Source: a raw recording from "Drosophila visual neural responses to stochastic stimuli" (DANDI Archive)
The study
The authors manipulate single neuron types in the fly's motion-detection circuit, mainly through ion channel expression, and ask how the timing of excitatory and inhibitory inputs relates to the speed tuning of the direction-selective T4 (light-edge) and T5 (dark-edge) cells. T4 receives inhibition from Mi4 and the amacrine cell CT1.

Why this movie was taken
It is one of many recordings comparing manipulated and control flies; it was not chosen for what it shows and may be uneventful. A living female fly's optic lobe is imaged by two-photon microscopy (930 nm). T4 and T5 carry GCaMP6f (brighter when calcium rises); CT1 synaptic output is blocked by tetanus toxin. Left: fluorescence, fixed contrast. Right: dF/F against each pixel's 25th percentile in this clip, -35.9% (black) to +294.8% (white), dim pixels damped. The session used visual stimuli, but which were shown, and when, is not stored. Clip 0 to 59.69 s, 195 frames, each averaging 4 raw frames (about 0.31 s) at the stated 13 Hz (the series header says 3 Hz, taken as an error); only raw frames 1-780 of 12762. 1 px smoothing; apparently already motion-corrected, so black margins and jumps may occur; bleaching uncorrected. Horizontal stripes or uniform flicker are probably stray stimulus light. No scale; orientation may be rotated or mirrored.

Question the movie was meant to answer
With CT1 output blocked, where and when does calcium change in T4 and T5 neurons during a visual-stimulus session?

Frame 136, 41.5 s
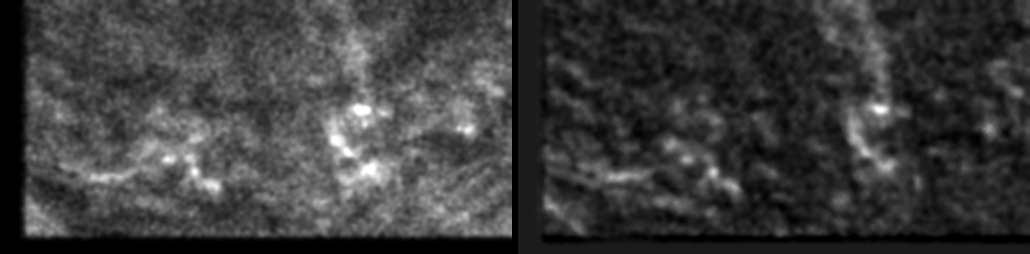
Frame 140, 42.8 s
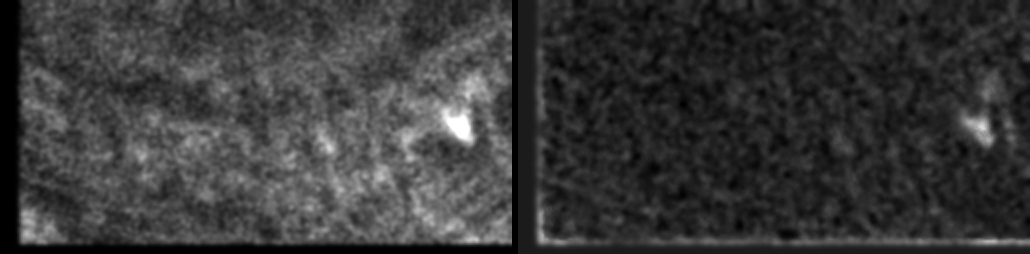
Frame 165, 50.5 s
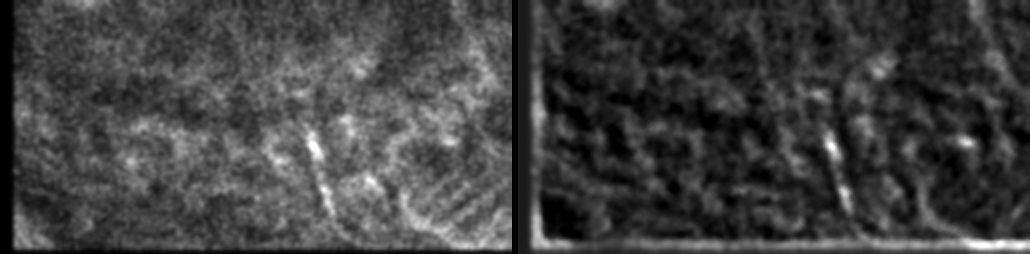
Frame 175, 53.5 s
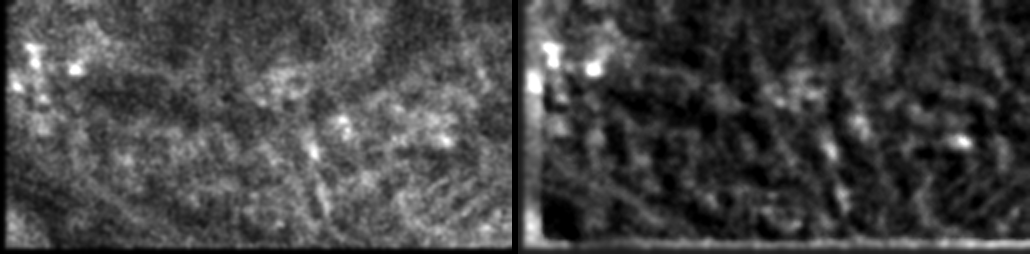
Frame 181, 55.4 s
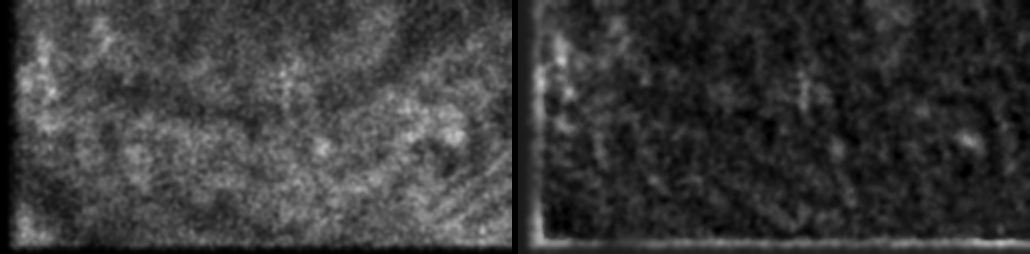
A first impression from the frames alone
Facing sites in both bands fire together along a column-like line. At 40.9-41.5 s a strand links a main-band patch to the fainter band, and at 56.0-56.3 s two foci face each other across the strip at nearly the same place, joined by a faint strand. In other work each T4/T5 terminal is confined to one lobula plate layer and neighbouring layers prefer opposite directions. If the bands are opponent layers, joint activity at one column could mean weakened direction selectivity, which is a plausible result of losing CT1 inhibition. If they are arbor and axon of the same cells, it is ordinary. The fainter band also fires without a facing main-band signal at 57.5-57.8 s, so coupling is not obligatory.

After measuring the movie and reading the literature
Facing sites often light up together across bands
In one fly, motion-detecting nerve cells facing each other across a dim gap brightened together in about half of the cases counted, probably because cells serving the same spot of the scene lie in register; whether the genetic block plays any part was not testable.

What could not be tested comes first. No movie labels the lobula plate layers, gives direction tuning or records the stimulus, and the one genetic control lacks the two-band view. Whether CT1 block matters is therefore unanswered, and one fly carries most of the evidence.

What is seen: in the main movie 14 of 27 merged upper-band events have a facing near-band event, against 7.8 expected from time shifts (p=0.011); 13 do not. The register is coarse, since sideways shifts of 80-100 px can still pair 9-12. Correlation between the bands peaks at zero offset (0.435) and fades over about five columns. It remains after removing the two headline events and the epochs shared by flies (0.371) and after widening the gap (0.412). The second CT1-blocked fly shows a weaker version (0.195) that nearly vanishes into the null range in the strictest version (0.107, 1 of 166), and one of its two event counts is not significant.

Of the two headline events, one fits. At frame 183 foci appear on both sides in the same 0.31 s frame, with a faint bridge. At frames 131-138 the main patch leads, and the far side is a weak strand 2-3 frames later. At frames 188-192 the far band fires nearly alone.

What is inferred: cells of different subtypes viewing about the same place are driven together, with crossing fibres supplying the strand. The nearest paper I opened reports that diagonal motion activates terminals shared by two cardinal directions, and anatomy shows T4/T5 fibres crossing the strata. If the strip divides layer pairs, which I infer from the fibre entry, the facing sites would be orthogonal, not opponent. Against this, the headline events fall outside the shared epochs, and removing those epochs barely lowers coupling, so the driving stimulus is unknown. One cell seen in both bands remains a serious rival, because compartments of one cell can differ in timing.

Could processing have made it? This is a single plane, not a projection. Averaging four raw frames hides order below 0.31 s, so "same frame" is not proof of simultaneity. Smoothing and enlargement widen spots and may help the faint bridge, but not a pairing across 52 px. The percentile baseline with large frame shifts brightens edges; margins were excluded. Out-of-focus light along a column is not excluded. The excerpt covers raw frames 1-780 of 12762, so rates may not represent the session.

Verdict: a modest, partly confirmed, likely ordinary pattern; the CT1 reading is untested. The source paper could not be opened.

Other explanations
1. One cell seen in both bands, including its crossing fibre: about 0.25. For: crossing fibres are known anatomy; in rec_15982280 frames 42-44 a fibre in the near band rises with a far-band patch. Against: different decay in B, 2-3 frame lag in A. Calcium can differ between compartments of one cell, so this is not excluded.
2. Out-of-focus light or local focus change brightening a column: about 0.12. For: a broad lateral falloff; shifts of up to about 15 displayed px; off-event seed maps raise off-column upper tissue too (0.44 for the B-upper seed). Against: coupling stays at 0.41 with a 52 px gap; a dip to 0.30 lies between the foci of B; far control regions stay flat in the event windows.
3. Weakened direction selectivity from loss of CT1 output: about 0.05. For: genotype only. Untested rather than refuted: no layers, tuning or control.
4. Coupling through lobula plate interneurons: about 0.03. Against: LPi transfer is inhibitory.

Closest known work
Nearest: PMC5047565 (opened in passages): diagonal motion activates T4/T5 terminals in regions overlapping those of two cardinal directions. Same: joint activity across direction preferences. Differs: intact flies, known stimuli, regional maps. Left as new: only the count of facing pairs in CT1-blocked flies, with stimulus and layers unknown.
PMC6797552 (opened): T4/T5 fibres cross the lobula plate strata. Explains a strand; anatomy only.
PMC8769539 (opened in passages): diagonal tuning of many layer A/B cells, topographic. No facing-pair counts in the passages read.
PMC7069908 (opened in passages): review; four layers, adjacent opposite layers linked by inhibitory LPi cells. No facing-pair counts in the passages read.
PMC8371135 (abstract only): CT1 among inputs carrying ON information to T5.
PMC13211874 (abstract only): blocking C2 and C3 affects directional signals; different cells.

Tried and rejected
Drift or shared motion as sole cause: re-registration, removal of the shared mode and time-shift nulls leave the coupling. Blur across the strip as sole cause: a wider gap keeps it at 0.412. The two events or shared epochs as sole cause: dropping both keeps 0.371.
Did not help or went against: lateral-offset pairing 9-12 at 80-100 px on some sides (my first draft wrongly gave 4-12 for 100 px or more, the correct range there is 4-11, with 9 and 12 at 80 px). Seed maps with the event excluded discriminate poorly (B upper seed: main 0.48, off-column upper 0.44). Strip ROI below z 4 in both events. Control rec_15982702 unusable.
The strip line was drawn partly by hand.

